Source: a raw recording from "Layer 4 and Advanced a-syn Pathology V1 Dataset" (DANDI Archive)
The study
Alpha-synuclein preformed fibrils, which seed Lewy-like aggregates, were injected into mouse primary visual cortex (V1), and neuronal calcium was imaged there in living mice: layer 4 at 3-6 months, and a Thy1-jRGECO1a group at an advanced stage, 11-13 months. This mouse belongs to the second group, 11 months after injection; the file does not say whether it received fibrils or was a control.

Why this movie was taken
It is one of many runs collected to follow V1 activity. It is labelled DG, read as drifting gratings; stimulus times are not stored. Two-photon imaging of jRGECO1a, a red calcium indicator in excitatory neurons that brightens when they fire; it does not label aggregates. Left: fluorescence, fixed contrast. Right: same field, rise above each pixel's 30th percentile in this clip, 0% (black) to +44% (white); fine speckle is noise, embossed edges are tissue motion. The clip covers 0-59.6 s in 150 frames, 0.4 s apart, from raw frames 119-718 of 1500 (10 per second). Four raw frames are averaged per frame, rigidly aligned (shifts up to 1 px) and smoothed, so brief events are blurred. Scale and depth are not given; the view may be rotated or mirrored.

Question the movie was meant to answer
Which cells or regions of this V1 field, if any, change in calcium signal during the run, when, and how strongly?

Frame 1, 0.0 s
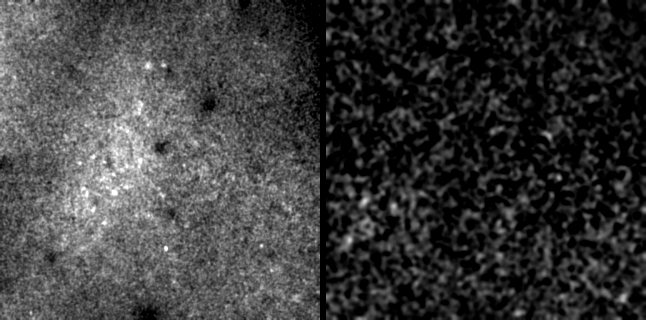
The tissue is a patch of mouse primary visual cortex in which excitatory neurons express jRGECO1a. When such a neuron spikes, voltage-gated channels admit calcium, which binds the sensor and brightens it; pumps and buffers then clear the calcium, so each burst leaves a signal lasting a few hundred milliseconds or more. In healthy V1, drifting gratings drive neurons tuned to particular orientations, while running and arousal shift activity more broadly. Alpha-synuclein aggregates could alter this firing by disturbing synapses or excitability, but this animal's treatment is unknown and the sensor does not show aggregates.

At this moment the network looks close to its resting level. Diffuse fluorescence fills the field, as expected from densely packed dendrites and axons, and few cell bodies stand out clearly. The dark round gaps are probably blood vessels cut across, or unlabelled cells. The small bright puncta, clustered in the brightest neuropil, could be processes, sensor accumulated in lysosomes (known for jRGECO1a), or lipofuscin in an ageing brain; brightness alone does not mean firing. The rise map holds mostly noise-like speckle, with a few slightly stronger spots beside the puncta-rich neuropil. These may be weak activity, but one frame cannot separate them from noise, and no cell is convincingly active yet.

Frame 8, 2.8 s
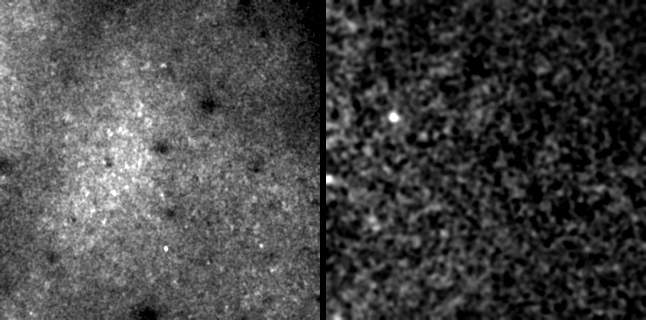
The V1 neuropil begins a slow, shared calcium rise while individual neurons stay almost silent. Diffuse fluorescence climbs about 3.5% between 0.0 and 2.8 s. It comes from many dendrites and axons too fine to resolve, so shared input would brighten them together; one small rise cannot yet be told from movement.

The clearest local changes are isolated points. Beside the puncta-rich neuropil, one small spot strengthens at 0.8-1.2 s and is gone by 1.6 s. At 2.8 s another compact spot passes the top of the rise scale in neuropil that had been nearly quiet. Both seem too small to be convincing cell bodies, so a burst in one neuron's dendrite or axon is possible.

A body in the upper neuropil brightens at 1.2 s and is dim by 2.0 s, while its small, bright neighbour hardly changes. Tissue moving out of focus should have affected both, so falling calcium in that one structure is the better explanation. The points at the field's rim are less trustworthy. Whether the 2.8 s spot decays like a calcium transient or persists will help show what it is.

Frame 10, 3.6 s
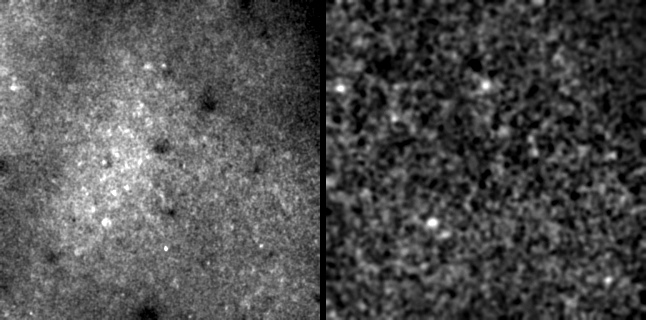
The shared neuropil rise steepens, and several compact bodies now start to brighten within it. Diffuse fluorescence gains a further 3% in 0.8 s, in every part of the field, which fits many processes receiving input together. The gaps and the small static puncta keep their contrast, so a change of depth explains little of it.

The 2.8 s spot stays past the top of the scale at 3.2 s and is clearly weaker at 3.6 s, while the neuropil around it is still brightening. Falling against a rising background, it behaves like a calcium transient in a dendrite, an axon or a small body whose spiking has stopped.

The strongest new candidate lies at the edge of the puncta-rich neuropil. A small spot rises at 3.2 s, then dims as a separate, rounder neighbour passes the top of the scale at 3.6 s. The rounder one is also clear in the fluorescence and could be a small soma filling with calcium. A compact spot in the upper neuropil and another body near the rim brighten in the same frame, and their common timing favours shared drive.

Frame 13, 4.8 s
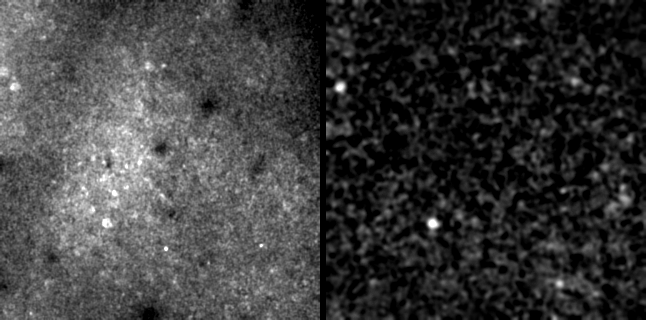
One excitatory neuron gives the first convincing somatic transient, at the crest of a response shared across the field. The round body at the edge of the puncta-rich neuropil, already past the top of the rise scale (+44%) at 3.6 s, grows at 4.0 s, stays there at 4.4 s, and has shrunk but not vanished by 4.8 s. While it peaks, a thin process lights up from one side, probably a dendrite filling as spikes spread back into it. By 4.8 s the body shows a dimmer centre, as expected of a soma whose nucleus excludes the sensor.

The diffuse neuropil signal peaks at the same moment, about 9% above its resting level, and falls to about 2% by 4.8 s. Several other bodies peak with it at 4.0 s: one at the rim, one in the upper neuropil, and a weaker neuron on the far side. Shared input followed by calcium clearance explains this joint rise and fall better than movement, because the vessel-like gaps and most static puncta do not change in step. In other V1 recordings, gratings drive the neuropil more reliably than single somata (PMC5519560), but no stimulus time is known here.

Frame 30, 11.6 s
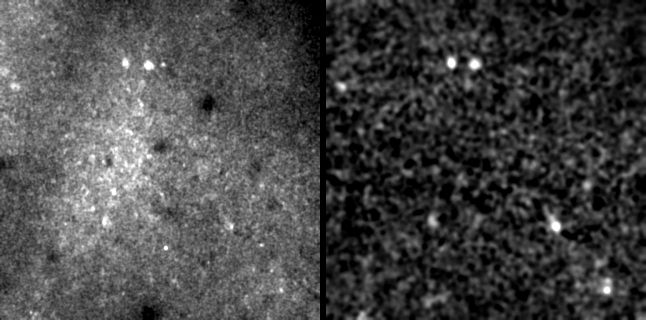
Several V1 neurons now fire repeatedly, and their bursts tend to fall on shared rises of the neuropil. The diffuse signal peaks near 7.4 s (about 4%) and again near 11.8 s (about 5.5%), with a trough at 9.2 s. Together with the 4.0 s crest, that is a rise roughly every 4 s, which points to recurring input.

A neuron on the far side follows this pattern closely. Faintly active at 4.0 s, it is bright at 7.2-8.0 s, silent at 9.2 s, and bright again at 11.6 s, when a thin process, probably a dendrite, lights up beside it. The soma beside the puncta-rich neuropil is quiet at 6.0 s, passes the top of the scale again at 10.4 s, and is weaker by 11.6 s. Its position and outline match its first burst, so it is the same cell.

One upper-neuropil body saturates at 10.4 s and its neighbour joins by 11.6 s. A small punctum close beside the first body stays steady throughout, so firing explains its swings better than focus. Grating onsets are a likely source of the repeated input, but arousal or running could also recur.

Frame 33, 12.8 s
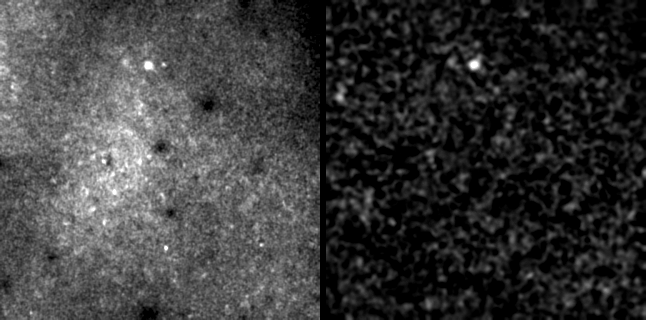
The shared response ends, and most of the active V1 neurons return toward rest together, while one structure in the upper neuropil keeps a high signal. The far-side neuron shows the clearest calcium decay. Its soma and thin process have dimmed by 12.0 s and are nearly gone by 12.4-12.8 s. This stepwise fall over about a second fits spiking that has stopped, with pumps and buffers clearing calcium from the sensor.

The soma beside the puncta-rich neuropil briefly strengthens at 12.0 s, halves by 12.4 s and is at baseline by 12.8 s. One of the upper pair holds through 12.0 s and then falls as steeply. The diffuse neuropil signal drops over the same interval, from about 5.5% to 1.6%. The gaps and puncta show no matching refocusing, so input that switches off for many cells at once is the likelier cause.

The other upper body stays at the top of the scale throughout, although the field around it dims. That suggests continued firing, or a body whose calcium is slow to clear. Its later decay would help separate the two.

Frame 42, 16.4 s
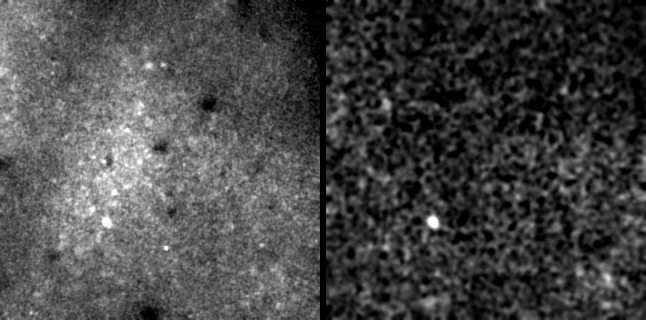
The soma that fired at 4.0 and 10.4 s now dominates the activity again. At the same place on the edge of the puncta-rich neuropil, its compact body rises at 14.0-14.4 s, exceeds the top of the rise scale by 15.2 s, shrinks slightly at 16.0 s and is strong again at 16.4 s. Calcium held high for over a second points to repeated spiking, with entry keeping pace with clearance; the dip and recovery may mark a second burst. In Thy1-jRGECO1a mice the signal halves within about 0.11-0.18 s of the last response peak (PMC6181368), so one brief burst could not last this long.

The upper body that stayed bright at 12.8 s has lost most of its rise by 13.6 s and all of it by about 14.0 s, while the small punctum beside it stays steady. That favours calcium clearance after firing.

By 16.4 s the neuropil brightens by about 6%, in all parts of the field but most strongly on the lower far side. This is another shared rise, a little over 4 s after the last, and some small spots join it there.

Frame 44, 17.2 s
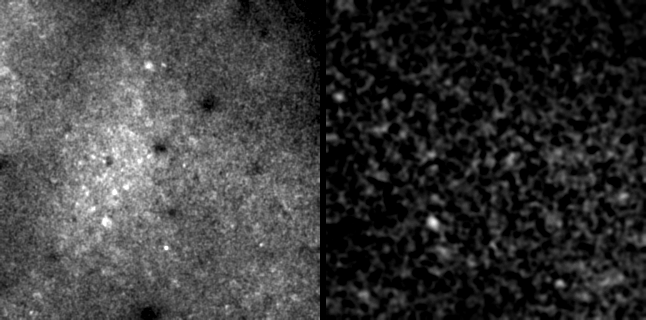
The dominant soma at the edge of the puncta-rich neuropil probably stops firing, or fires much less, as the shared response ends. Its body stays past the top of the rise scale through 16.8 s, then shrinks and dims by 17.2 s, with a clear signal remaining. With spiking slowed, pumps and buffers would outpace calcium entry, and a partial drop within 0.4 s fits jRGECO1a's decay. Averaging blurs the true rate.

The diffuse neuropil signal falls with it, from about 6% above rest at 16.4 s to 1.5% at 17.2 s. A common loss of input would lower both. The far dark profile looks somewhat clearer, so a small movement may add to the fall, but other gaps do not sharpen in step.

In the lower far-side neuropil, the brightest spot peaks around 16.8 s and fades by 17.2 s, while a smaller neighbour that appeared at 16.8 s persists. That could be local activity in a few processes. The wider brightening there fades with the field, as a shared neuropil response should once its drive stops.

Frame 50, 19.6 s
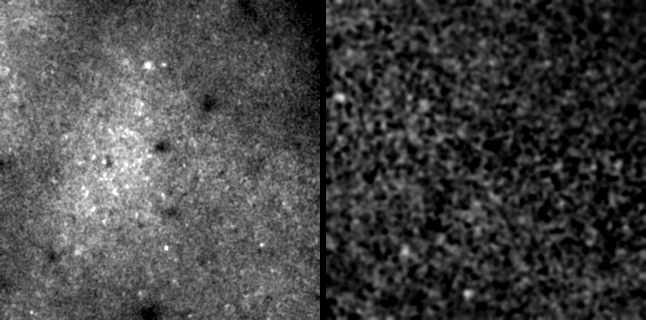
The dominant soma falls silent, and the neuropil passes from a trough into a new shared rise. The soma's remaining signal is faint at 17.6 s and gone by 18.0 s. It stays absent at 19.6 s, although the neuropil has recovered by then, so calcium clearance after spiking stopped explains the loss and this soma has not joined the new response.

The diffuse signal is lowest at 18.0 s, about 1.5% below its resting reference, and reaches about 6% above it at 19.6 s. The rise covers the whole field and comes about 3.2 s after the last crest, continuing the earlier spacing of roughly 4 s. Many processes receiving input together fit this better than a depth shift, since the gaps and most static puncta keep their contrast.

A small body near the field's rim strengthens at 17.6-18.0 s, during the trough, weakens, then brightens again at 19.6 s. Two weak bursts are possible, but its rim position leaves movement open. Two faint spots beside it, seen around 18.0 s, do not last. Two new compact spots at 19.6 s below the puncta-rich neuropil could be the start of activity.

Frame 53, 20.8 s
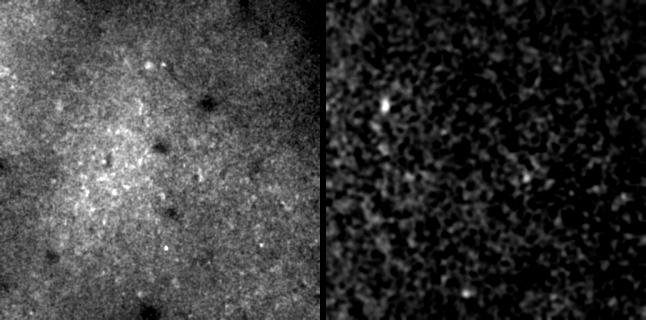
A newly active excitatory neuron, or a thick process of one, probably fires between the puncta-rich neuropil and the bright neuropil at the near rim. Its compact oval profile is absent at 19.6 s, past the top of the rise scale at 20.0 s, largest at 20.4 s, and slightly weaker at 20.8 s. It peaks just after the shared neuropil rise, while the surrounding field is dimming, which favours calcium entry during a short burst of its own. Faint spots trailing below it at 20.8 s could be part of its dendrite, but barely exceed noise.

Of the two spots that appeared at 19.6 s, the lower one strengthens through 20.0-20.4 s and then weakens, supporting a small local transient. The other is gone by 20.4 s, so it remains unproven.

The diffuse neuropil signal falls from about 6% at 19.6 s to about 1% at 20.8 s. That brief time course resembles the earlier shared rises and fits input that has ended, followed by clearance. A new far-side spot at 20.8 s, beside a small dark gap, is still only just above noise.

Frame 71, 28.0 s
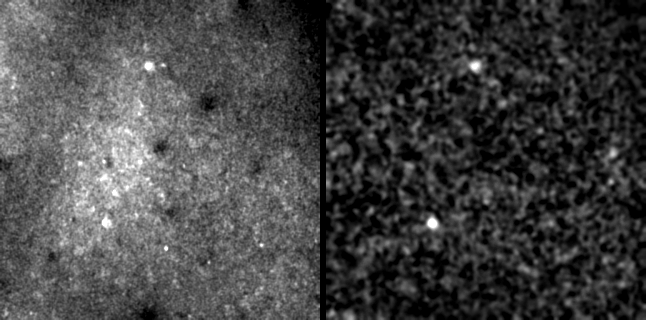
V1 neurons keep firing in brief bursts, some of them cells seen before, with quiet gaps between. A far-side spot, only just visible at 20.8 s, passes the top of the scale at 21.2-21.6 s and is gone by 22.0 s, a short transient while the field is dim. The soma at the edge of the puncta-rich neuropil that fired at 4.0, 10.4 and 16.4 s saturates at 22.8-23.2 s, is near baseline by 24.4 s, brightens moderately around 25.6 s and saturates again at 28.0 s. A small bright punctum stays at its side when it is quiet, so it has not left the focal plane.

A second body within that neuropil saturates at 25.2-26.0 s and has fallen by half at 26.4 s. The larger upper body brightens at 22.0-23.2 s, 25.6 s and 28.0 s, the first with little field-wide rise, which favours its own firing. The oval neuron active at 20.8 s is quiet by 22.0 s.

The neuropil rises weakly near 22.8 s, then by about 4% at 25.2 s and 5% at 28.0 s. Shared input therefore continues, with weaker and less regular steps here.

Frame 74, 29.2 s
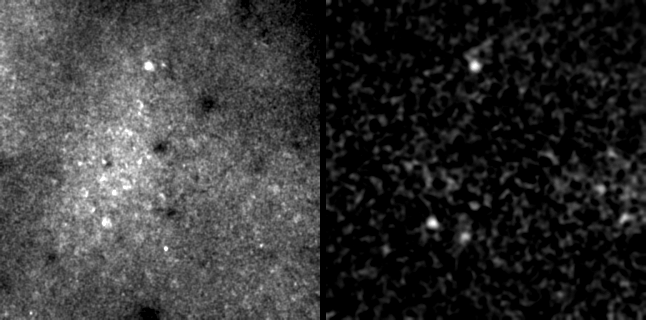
Two V1 neurons stay active together for over a second while the shared response around them ends. The soma at the edge of the puncta-rich neuropil stays past the top of the rise scale through 28.8 s and only shrinks slightly by 29.2 s. That is longer than a single brief spike burst would normally last with jRGECO1a, so calcium is probably being replenished by repeated spiking that is now slowing. The larger upper body also stays bright, and by 29.2 s a faint thin process extends from it, perhaps a dendrite, though it barely exceeds noise.

The diffuse neuropil signal falls steadily, from about 5% above its resting reference at 28.0 s to 1% below it at 29.2 s. The two bodies outlast it, so their firing is not a simple copy of the common input, and the fall does not hide them as a loss of focus would.

Beside the soma, a diffuse patch appears by 28.8 s and condenses into a small spot at 29.2 s. A far-side spot peaks around 28.4-28.8 s, then weakens as two neighbours brighten. These may be local activity in processes, which starts as the field dims.

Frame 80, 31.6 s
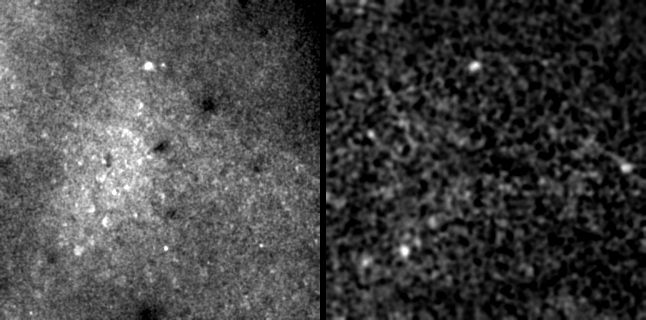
Activity passes from one small group of V1 neurons to another, each brightening for about a second or less, some in the trough between shared rises. The soma at the edge of the puncta-rich neuropil drops sharply at 29.6 s and is gone by 30.0 s, as expected if its spiking stopped. It rises again, more weakly, at 31.2 s as the neuropil recovers, probably a new small burst. The spot beside it, which I had left open, peaks at 29.6 s, and a neighbour peaks at 30.0 s; both rise while the field is dark, which favours local calcium entry.

The clearest new burst comes from a body on the outer side of that neuropil. It reaches the top of the scale at 30.0 s with a thin process, probably a dendrite, stays there at 30.4 s, then fades by 31.2 s, consistent with spiking followed by clearance.

The larger upper body dims and brightens again by 31.2 s. The neuropil is lowest at 30.0 s, about 3% below its resting reference, and is 5% above it at 31.6 s. Another compact body saturates below the neuropil at that crest, so shared input probably contributes.

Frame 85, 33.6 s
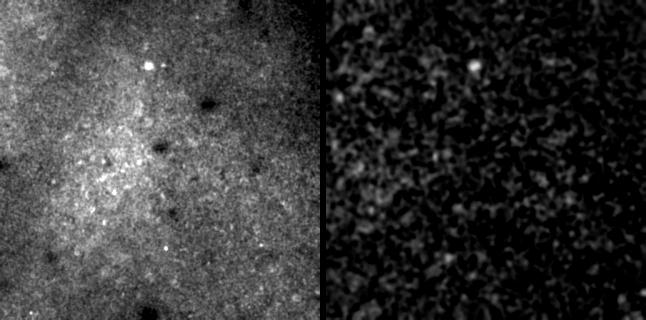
A group of neurons or thick processes below the puncta-rich neuropil fires briefly in staggered order on a shared rise, then falls nearly silent. The compact body that saturated at 31.6 s weakens at 32.0 s and is gone by 32.4 s. Its neighbour is saturated at 32.0-32.4 s, and a body farther out peaks at 32.0 s. Next in line is the familiar soma at the neuropil's edge, moderately active since 31.2 s and slightly stronger at 32.4 s. Hundreds of milliseconds between peaks is far too slow for a spike travelling along one dendrite, so separate cells with loosely shared drive seem likelier. Another body toward the vessel-like gap at the near rim also peaks at 32.4 s.

The neuropil signal fades slowly, from about 5% at 31.6 s to under 1% at 33.6 s, and most of these bodies fade with it, as expected when common input ends. The far-side rim spot seen at 31.6 s does not persist.

The larger upper body dips around 32.4 s, then rebrightens by 33.2-33.6 s against the dimming field. Its small neighbour does not follow, which fits renewed firing.

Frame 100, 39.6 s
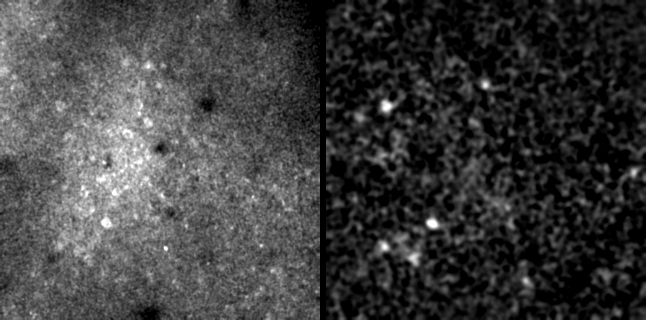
The soma at the lower edge of the puncta-rich neuropil fires two more bursts, one on each of two shared rises. Its calcium signal is moderate at 34.4 s, past the top of the rise scale at 34.8-35.6 s, fades over more than a second to baseline by about 38.0 s, and saturates again at 39.6 s. A small static punctum marks its side during the quiet phase, and the second burst shows a ring with a dim centre, as expected of a nucleus that excludes the sensor. The far-side neuron joins the first rise, at 34.8 s.

The larger upper body stays bright from 34.4 to 37.6 s, strongest near 36.0-36.4 s, then loses its rise within about 0.8 s. Continued spiking that stops abruptly fits this, since its small neighbour remains visible at 38.4 s.

After near silence at 38.0-38.4 s, a body in the upper part of the neuropil saturates at 38.8-39.2 s. By 39.6 s several others, including the oval neuron of 20.4 s, are bright together and one is saturated, while the neuropil rises by 3-4% from its trough. Common input is the simplest explanation.

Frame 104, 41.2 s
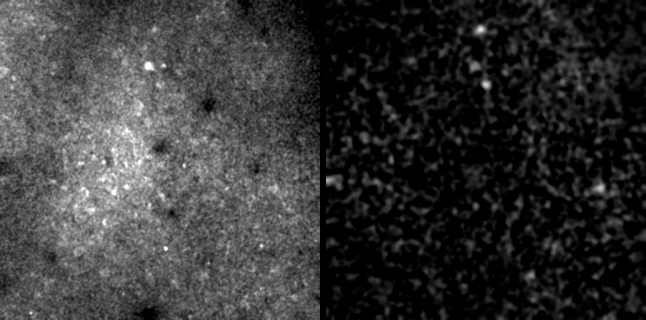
The neurons recruited around 39.6 s stop firing in staggered order as their shared response fades. The oval body in the upper, outer neuropil falls first, weak by 40.0 s and gone by 40.4 s. The soma at the lower edge of the puncta-rich neuropil and its outer neighbour peak around 40.0 s, and the soma still saturates at 40.4 s. A separate far-side neuron reaches its own peak at 40.4 s, with a faint round profile in the fluorescence, and is gone by 41.2 s. A compact spot in the upper neuropil, also active at 4.0 s, peaks last, at 40.8 s.

These offsets show that the cells do not spike in lockstep. They still fall within about a second of one neuropil rise, so common drive could recruit them with different delays and burst lengths.

The neuropil signal drops from 3% at 39.6 s to about zero by 41.2 s, and the soma's steep loss after 40.4 s fits clearance of calcium once spiking ends.

The larger upper body brightens again at 40.8-41.2 s while the field dims. Its small neighbour does not change with it, so another burst is likelier than a shift of focus.

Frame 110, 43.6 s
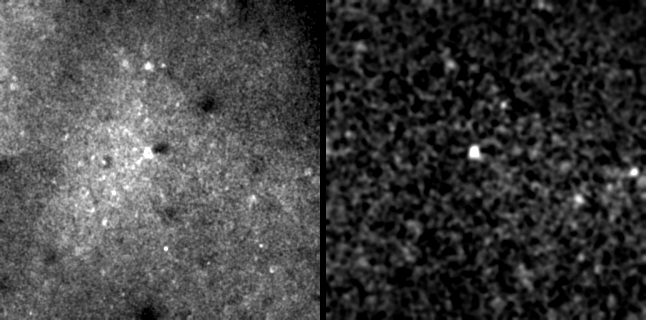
One excitatory neuron, or a thick process of one, starts a strong calcium transient as the next shared rise arrives. Its compact body lies beside a dark vessel-like gap at the edge of the puncta-rich neuropil. It is weak at 42.8 s, clear at 43.2 s and past the top of the rise scale at 43.6 s. The adjacent gap stays visible, so a burst of spikes explains this jump better than refocusing alone.

Before that, a spot in the outermost upper neuropil holds through 41.6 s, weakens at 42.0 s and is gone by 42.4 s while the far profile is still sharp, which fits calcium clearance.

On the far side, a spot near the rim grows from 43.2 s and another appears at 43.6 s, while the smaller upper body seen at 11.6 s begins to rise. The neuropil climbs with them, from about 1% below its resting reference at 41.6 s to 4% above it at 43.6 s, 4 s after the last crest. The repeated spacing makes shared input more likely than a chance depth shift.

The larger upper body rises moderately at 42.4 s, then weakly, so much of its brightness is a high baseline between bursts.

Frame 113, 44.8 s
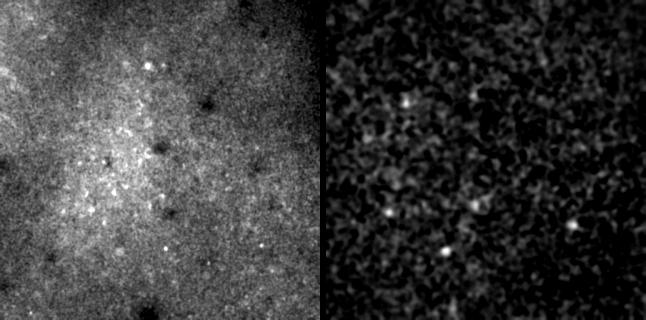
The neuron or thick process beside the vessel-like gap finishes its burst, and weaker signals begin elsewhere. Its calcium stays past the top of the rise scale through 44.0 s, is clearly reduced at 44.4 s, and is nearly gone by 44.8 s. Spiking that stopped after 44.0 s, followed by clearance, fits this stepwise fall. The neuropil signal also eases, from about 4% to under 2%, as the shared rise ends. The far-side rim spot is already much weaker at 44.0 s.

Below the puncta-rich neuropil, a body is faint at 44.4 s and bright at 44.8 s, with a soft round profile in the fluorescence that could be a small soma. A lower far-side spot and one in the outer upper neuropil hold over the same two frames. They rise while the neuropil around them is falling, which suggests local firing rather than the shared drive, although structures entering focus could look the same. A spot beside a small dark gap brightens again where one peaked at 30.0 and 38.8 s. Its recurrence at one place makes a real, small active structure plausible, but its edge position leaves movement possible.

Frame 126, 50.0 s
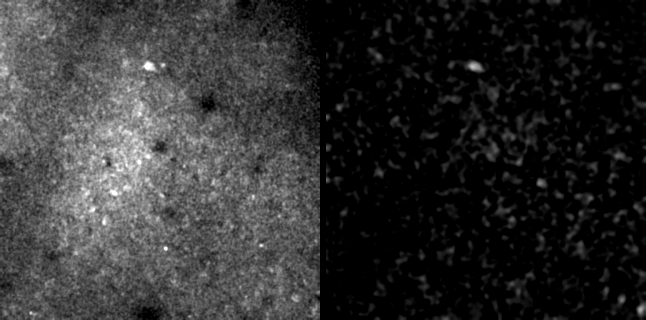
The network quietens, passes through one weak shared rise, and then two structures fire one after the other. Most spots from 44.8 s are weak or gone by about 45.6 s. The body below the puncta-rich neuropil fades more gradually and is gone by 46.4 s, consistent with calcium clearance.

Near 47.2-47.6 s the neuropil lifts by only about 1%. The far-side neuron of 4.0, 7.6 and 11.6 s brightens again with it, and the familiar soma at the neuropil's edge gives a weak signal; both are quiet by 48.8 s. Their recurrence at fixed places, on another rise about 4 s after the last, makes small responses plausible.

The clearest new transient comes from a probable small soma near the far-side corner, also bright at 8.0 s. It peaks at 49.2 s, with a matching round profile in the fluorescence, and only a weak trace remains at 50.0 s. A short spike burst fits, though its rim position leaves movement possible.

The larger upper body has no rise at 48.4-49.2 s, returns at 49.6 s, and is bright and elongated at 50.0 s. The field is dim, so renewed firing fits; the elongation could be a process filling with calcium.

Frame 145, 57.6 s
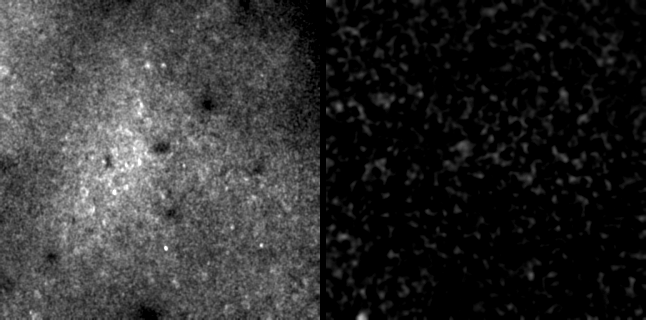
V1 neurons keep firing sparsely, with different cells active at different moments, and the field ends nearly silent. The larger upper body is bright at 50.0-51.2 s, lost by 52.0-52.4 s, past the top of the rise scale at 55.2 s, weak at 56.4 s and no brighter than its small neighbour by 57.6 s. That neighbour stays steady, and dark profiles are clear both when the body is bright (51.2 s) and when it is dim (52.4, 57.6 s). Repeated calcium bursts therefore explain these swings better than focus.

Single structures brighten elsewhere. Two adjoining spots past the vessel-like gap peak at 52.0 s and linger at 52.4 s. A small body on the lower far side saturates at 54.4-54.8 s, and another far-side spot at 55.2 s. At 56.0-56.4 s the ring-like soma at the lower edge of the puncta-rich neuropil, the cell active at 40.0 s, brightens and is quiet by 57.2 s, consistent with a short burst and clearance.

The neuropil makes two smaller rises, near 51.6 s and 54.4-55.2 s, and then sinks to its lowest level by 57.6 s. The shared drive is weaker here but keeps roughly its earlier spacing. The last rim spot may be movement.

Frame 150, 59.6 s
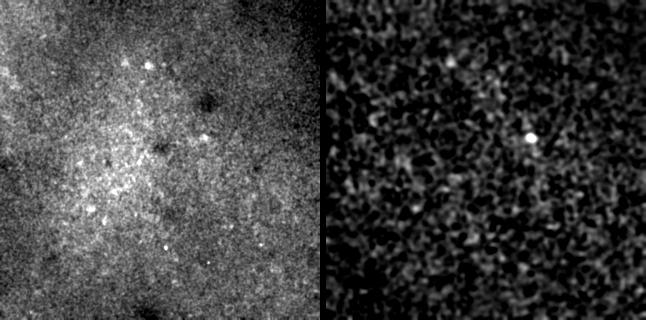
One excitatory neuron, or a thick process crossing the plane, starts a strong calcium transient as the clip ends, on a new field-wide rise. Its compact body lies between the vessel-like gap and the far dark profile. It is absent at 58.8 s, clear at 59.2 s and past the top of the rise scale at 59.6 s, as expected if a spike burst lets calcium in. Its decay is not recorded.

The larger upper body, quiet at 58.0 s, brightens at 58.4-58.8 s while the neuropil is still near its lowest level, supporting another burst of its own. By 59.6 s its rise has weakened, while the smaller upper body seen at 11.6 s has strengthened since 59.2 s.

The neuropil climbs by about 7% between 58.0 and 59.6 s, much as it did at earlier crests. The coarse speckle of the last frame is partly added noise, but this climb begins before it and fits renewed shared input.

Overall, this field shows sparse, staggered and sometimes repeated bursts on neuropil rises about every 4 s. The regular spacing suits repeated gratings, but without stimulus times or treatment neither gratings nor aggregates can be credited.

